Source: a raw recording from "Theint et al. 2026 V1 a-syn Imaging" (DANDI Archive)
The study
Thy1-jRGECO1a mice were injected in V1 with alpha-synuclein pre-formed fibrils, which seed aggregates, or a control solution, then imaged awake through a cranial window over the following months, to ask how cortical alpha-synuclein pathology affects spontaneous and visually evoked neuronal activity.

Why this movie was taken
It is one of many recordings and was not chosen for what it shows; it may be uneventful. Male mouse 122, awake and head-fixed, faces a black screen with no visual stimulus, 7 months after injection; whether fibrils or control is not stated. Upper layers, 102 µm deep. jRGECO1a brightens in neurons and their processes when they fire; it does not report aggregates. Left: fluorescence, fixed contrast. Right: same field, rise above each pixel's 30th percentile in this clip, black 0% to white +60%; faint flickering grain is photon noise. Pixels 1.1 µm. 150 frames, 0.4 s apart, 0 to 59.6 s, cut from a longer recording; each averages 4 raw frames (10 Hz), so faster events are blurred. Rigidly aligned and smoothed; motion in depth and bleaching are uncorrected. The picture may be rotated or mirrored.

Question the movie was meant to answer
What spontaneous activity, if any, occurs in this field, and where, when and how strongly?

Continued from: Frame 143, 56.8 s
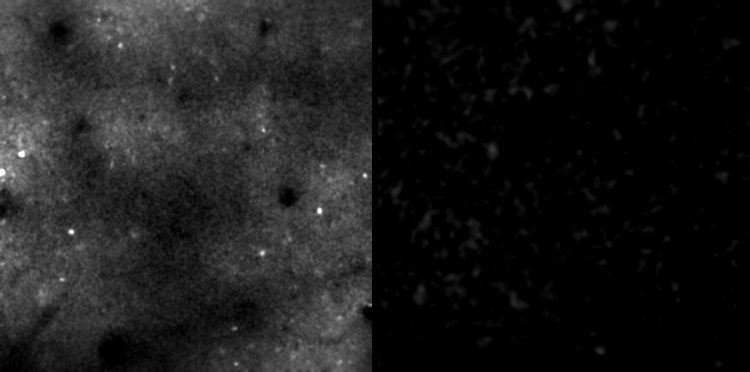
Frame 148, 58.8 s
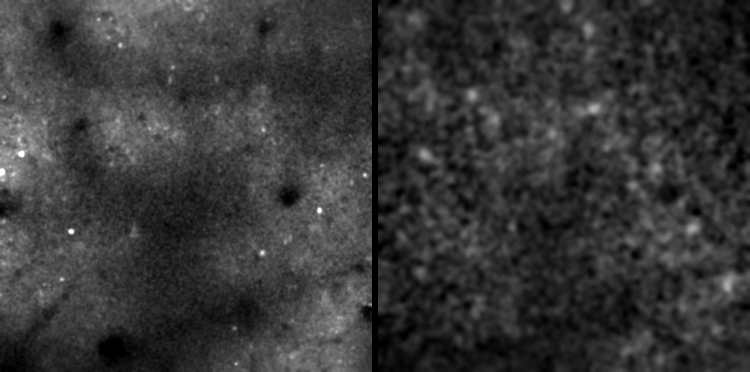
The neuropil rises weakly, subsides and rises again more strongly, as another bout of loosely synchronous input to axons and dendrites could produce. The first rise is broad at 57.2 s. By 57.6 s most of it has faded, while one corner stays raised and holds a compact spot; the corner is mostly below reference by 58.0 s. A patchy recovery at 58.4 s becomes field-wide, about 11%, at 58.8 s.

Beside the bright puncta at one margin, the ring-shaped cell seen repeatedly before is faint at 57.2 s, peaks at 57.6 s about 40% up and is gone by 58.0 s. It grows as the surrounding field fades, so it is firing on its own schedule. A different spot on that side, about 40% up at 58.4 s, persists at 58.8 s; it sits where a neighbour of that cell fired at 3.2 s and is probably the same cell or process active again.

Several other spots appear only with the final rise, one beside the punctum near a round vessel. The static puncta are unchanged through this rise, so it more probably reflects calcium in many processes than movement in depth.

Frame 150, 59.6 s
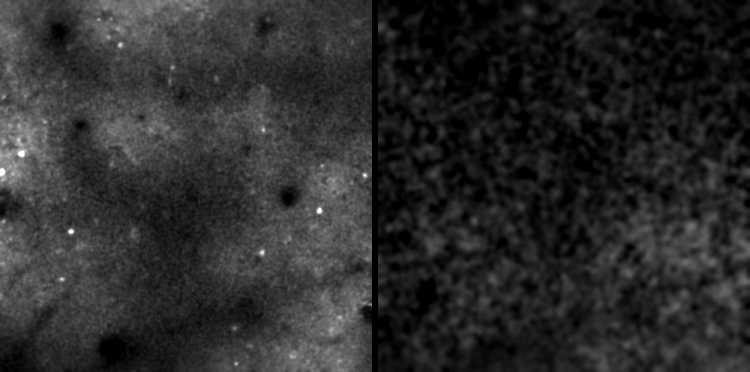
The neuropil's last broad rise ends unevenly, as loosely synchronous input might do if it lapsed in one region while a local group of axons and dendrites stayed active. The rise holds near 10% at 59.2 s, but most of its compact spots are fading; a few persist, dimmer, as decaying calcium transients would. By 59.6 s about half the field has dropped to 3 or 4% above reference, while neuropil around and beyond the punctum near the round vessel stays about 10% up. Static puncta hold steady, so this unevenness is probably regional activity, though a slight tilt of the plane is not excluded.

Over the minute, this field shows recurrent, weak neuropil rises, about 5 to 14% over reference and mostly lasting one to two seconds. They spread across the whole field and are not accompanied by changes in static puncta or by sideways shifts, so they are probably shared calcium activity in axons and dendrites. On top of them, small cell bodies and processes fire briefly, many of them more than once at the same place, and most densely during the last twelve seconds.

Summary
The neuropil near the layer 1/2 border is a mesh of pyramidal-cell dendrites and axons, with a few small cell bodies. Firing admits calcium, which jRGECO1a reports; in this mouse type its signal halves in about 110 to 180 ms (PMC6181368). With no visual stimulus, drive should come from cortical networks and brain state.

Over the minute the neuropil rose weakly and repeatedly, by 5 to 14%, usually for one to two seconds, for example at 7.2, 11.2, 16.4, 21.6, 29.2, 42.4, 48.4, 52.4 and 55.6 s. Low periods, as at 1.2, 20.4, 44.0 and 47.2 s, separated the rises, and some falls took one frame. This fits loosely synchronous input. Bright static puncta kept their brightness to within a few per cent throughout, so depth movement probably contributed little.

Brief compact signals appeared on top, several of them ring-shaped cell bodies. A row of puncta shrank and faded between 16.0 and 17.2 s. A clipped cell at the field's edge rose about 80% by 48.4 s, then decayed. A cell at 52.0 s faded over about a second, and three profiles appeared at 55.2 s. Local events were most frequent in the last quarter, notably from 48 s.

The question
The movie answers this largely. Sparse local activity is present: compact signals rise within 0.4 to 0.8 s, often fade over 0.4 to 1.2 s, and often follow a different course from the surrounding neuropil. The best examples are at 2.8–3.6, 22.8–23.2, 32.8–34.4, 48.4–49.2, 52.0–52.8, 52.8–53.6 and 55.6–56.8 s. They are scattered over the field, and the strongest reach 80 to 98% above reference. About 160 exceed a local threshold at about 90 places, a third of which are active more than once.

Broad neuropil rises are much weaker and are shared: patches stay correlated (0.93 at 30–60 µm, 0.68 beyond 330 µm), as reported for V1 neuropil (PMC5519560). They are probably calcium, but a population signal with no record of running, pupil or depth cannot prove it, and low periods do not show silencing. One field of unstated treatment says nothing about alpha-synuclein's effect.

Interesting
1. Activity sometimes begins or persists on one side: one corner stands out at 24.0, 33.2, 39.6 and 46.4 s, and one side stays raised at 59.6 s. Local input could differ across the field; a tilting plane could mimic this, although static puncta show no sign of it. Confidence is moderate to low. Volumetric imaging with a calcium-insensitive reference and running or pupil records would test it.

2. Ring-shaped profiles about 9 to 13 µm across fire repeatedly at fixed places. One beside the margin puncta is active at 3.6, 11.2, 27.2, 52.0 and 57.6 s, and one cut off by the edge at 4.0, 27.6, 30.4, 41.6 and 56.0 s. They are probably small neuronal cell bodies with indicator excluded from the nucleus. Confidence is high that they are real transients, good that they are cell bodies and low on cell type. A high-resolution stack with a structural label would identify them.

3. Several very bright puncta persist throughout with little change even when the neuropil around them swings. They could be lipofuscin or indicator accumulated in lysosomes, as reported in Thy1-jRGECO1a lines (PMC6181368). Confidence is high that they are not simply firing processes and low on their nature. Spectral imaging, indicator-negative littermates and lysosomal staining would separate these.

